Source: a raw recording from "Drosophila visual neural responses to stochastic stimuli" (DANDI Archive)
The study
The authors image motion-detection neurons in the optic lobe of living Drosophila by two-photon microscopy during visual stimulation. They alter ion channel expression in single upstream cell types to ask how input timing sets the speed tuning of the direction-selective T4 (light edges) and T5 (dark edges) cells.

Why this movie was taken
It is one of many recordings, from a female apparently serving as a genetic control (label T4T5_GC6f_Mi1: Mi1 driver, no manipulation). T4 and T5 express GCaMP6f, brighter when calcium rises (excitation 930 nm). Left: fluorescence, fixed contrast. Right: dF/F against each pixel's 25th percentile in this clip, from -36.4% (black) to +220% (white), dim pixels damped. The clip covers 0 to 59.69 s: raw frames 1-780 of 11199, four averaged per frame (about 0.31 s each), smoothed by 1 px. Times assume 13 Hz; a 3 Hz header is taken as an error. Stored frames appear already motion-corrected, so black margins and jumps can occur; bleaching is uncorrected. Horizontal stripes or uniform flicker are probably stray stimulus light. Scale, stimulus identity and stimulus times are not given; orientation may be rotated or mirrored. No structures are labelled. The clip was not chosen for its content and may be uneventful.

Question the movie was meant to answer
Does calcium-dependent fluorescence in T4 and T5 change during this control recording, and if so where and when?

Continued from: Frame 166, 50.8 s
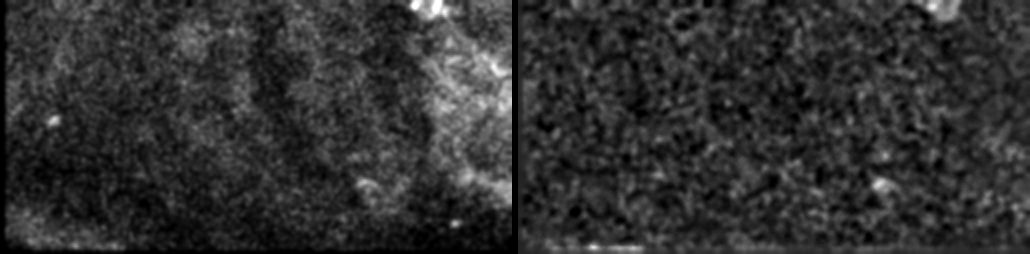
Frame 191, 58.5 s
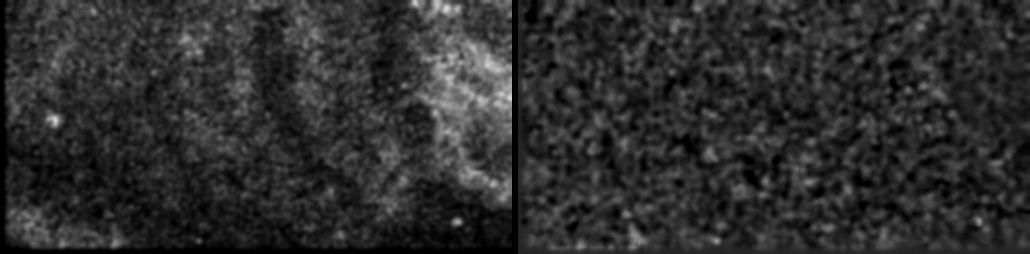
The weak drive to the T4/T5 processes near the lower end of the flank does not build into another sustained response, and these cells return to resting calcium. The compact bead loses most of its rise by 51.7 s, recovers partly at about 53.5-53.8 s, and is at baseline from 54.2 s. Input was therefore probably intermittent and too weak or poorly matched to recruit the row active in the first seconds.

The cluster at the upper border stays at roughly twice its resting fluorescence from about 51 to 54 s, then declines gradually and has no clear rise at 58.5 s. Its neighbour, a bright spot at the same border, stays constant throughout, which favours prolonged calcium in a few cells over alignment changes; slow focus drift remains possible. Lasting several seconds beside the presumed cell-body cortex, it resembles the flank's earlier slow signal more than the brief waves in the layers.

The inner neuropil shows no new wave. This pause has lasted about 23 s, comparable with the 19 s between the first and second waves, and the background light has stayed low for most of it, as on a dark, static screen.

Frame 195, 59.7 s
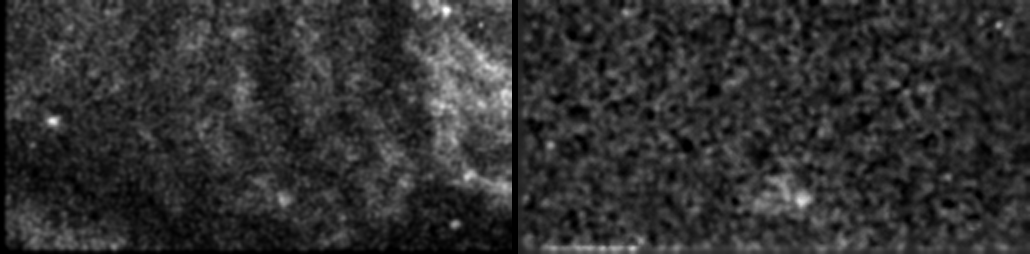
A new group of T4/T5 terminals begins to load calcium just as the clip ends, breaking about 24 s without a strong response in the inner bands. It lies at the lower end of the band farthest from the flank and is at noise level through 59.4 s. By 59.7 s GCaMP6f reports one intense bead with a weaker, patchy cluster on its far side from the flank, and both also brighten in raw fluorescence.

This is close to the site where the 11-13 s wave began, and the background light has just started to climb again, as it did then. The same direction of light edge is therefore probably being repeated, and another control fly also lights the lower part of the corresponding band at this moment. If so, the same T4 subtype responds again after about 48 s, but one time point cannot show spread or direction.

The far bright spot is steady over this last step, so sudden calcium entry fits better than tissue movement. The bead may be a strongly driven terminal, and the haze its neighbours or finer branches of the same cell. The flank shows no clear response.

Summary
T4 and T5 compare delayed and undelayed signals from neighbouring visual columns. Motion in a cell's preferred direction depolarizes it and admits calcium, which GCaMP6f reports. The imaged tissue is almost certainly the lobula plate, with its layers seen as arching bands and the bright flank as the probable cell-body cortex. Most labelled processes stayed near resting calcium, and responses were local and episodic. Processes at the lower end of the flank responded from about 1.5 s, held calcium high until about 4.9 s and cleared by about 10 s. A wave climbed the outermost band from 11.4 to 13.5 s. A second ran down the neighbouring band from 32.9 to 35.1 s, at nearly the same pace in the opposite direction. Each site lost about half of its rise or more within 0.3 s. A weak rise scattered over several bands came at 22.5-28 s, and a small one near the flank at 49-54 s. A new group switched on at 59.7 s, near where the first wave began. Both waves probably trace light edges moving in opposite directions through two layers of opposite preference.

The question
Yes, calcium-dependent fluorescence changes, and the movie answers where and when clearly for the strongest events. The lower flank responds at about 1.5-10 s, the outermost band at 11.4-13.5 and 59.7 s, and its neighbour at 32.9-35.1 s. The frames at 12.0 and 34.8 s show local rises in both dF/F and raw fluorescence while the far bright spot stays nearly fixed; 21.5 s shows most of the tissue quiet. The weak rises at 22.5-28 s and the upper-border cluster at 49-58 s are less certain, because slight movement or focus drift could contribute. Uniform background light, probably from the screen, rises around both waves, falls at about 21-26 and 46-50 s, and follows nearly the same course in two other control flies, whose matching bands respond at about the same times. This points to T4 in the waves and T5 in the weak rise. It is indirect: without stimulus records the movie cannot prove cell type, name the directions or measure speed tuning.

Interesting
1. Two adjacent bands carried waves in opposite directions at speeds within a few per cent. If the flank is the posterior cortex, they would be layers 1 and 2, which prefer opposite horizontal directions (PMC5582866). The opposition is quite sure, the layer names are a guess. Test: present edges in four directions and stain the layers afterwards.

2. Light increases came with strong waves here, light decreases with only weak, scattered rises, although another control fly gave clear waves at both. T5 terminals may be poorly sampled in this plane, or less responsive in this fly. Confidence is moderate to low. Test: repeat light and dark edges at several depths with separate T4 and T5 drivers.

3. The flank's rim cleared calcium over seconds, but the layers within about 0.3-0.6 s. The flank response also came while background light was steady and had no clear counterpart at that time in the other controls, so it may not be a response to an edge. Larger compartments, prolonged drive or slower extrusion could explain its tail. The difference is fairly sure, its cause is not. Test: image cell bodies and terminals together during identical brief stimuli and in darkness, with voltage alongside calcium.

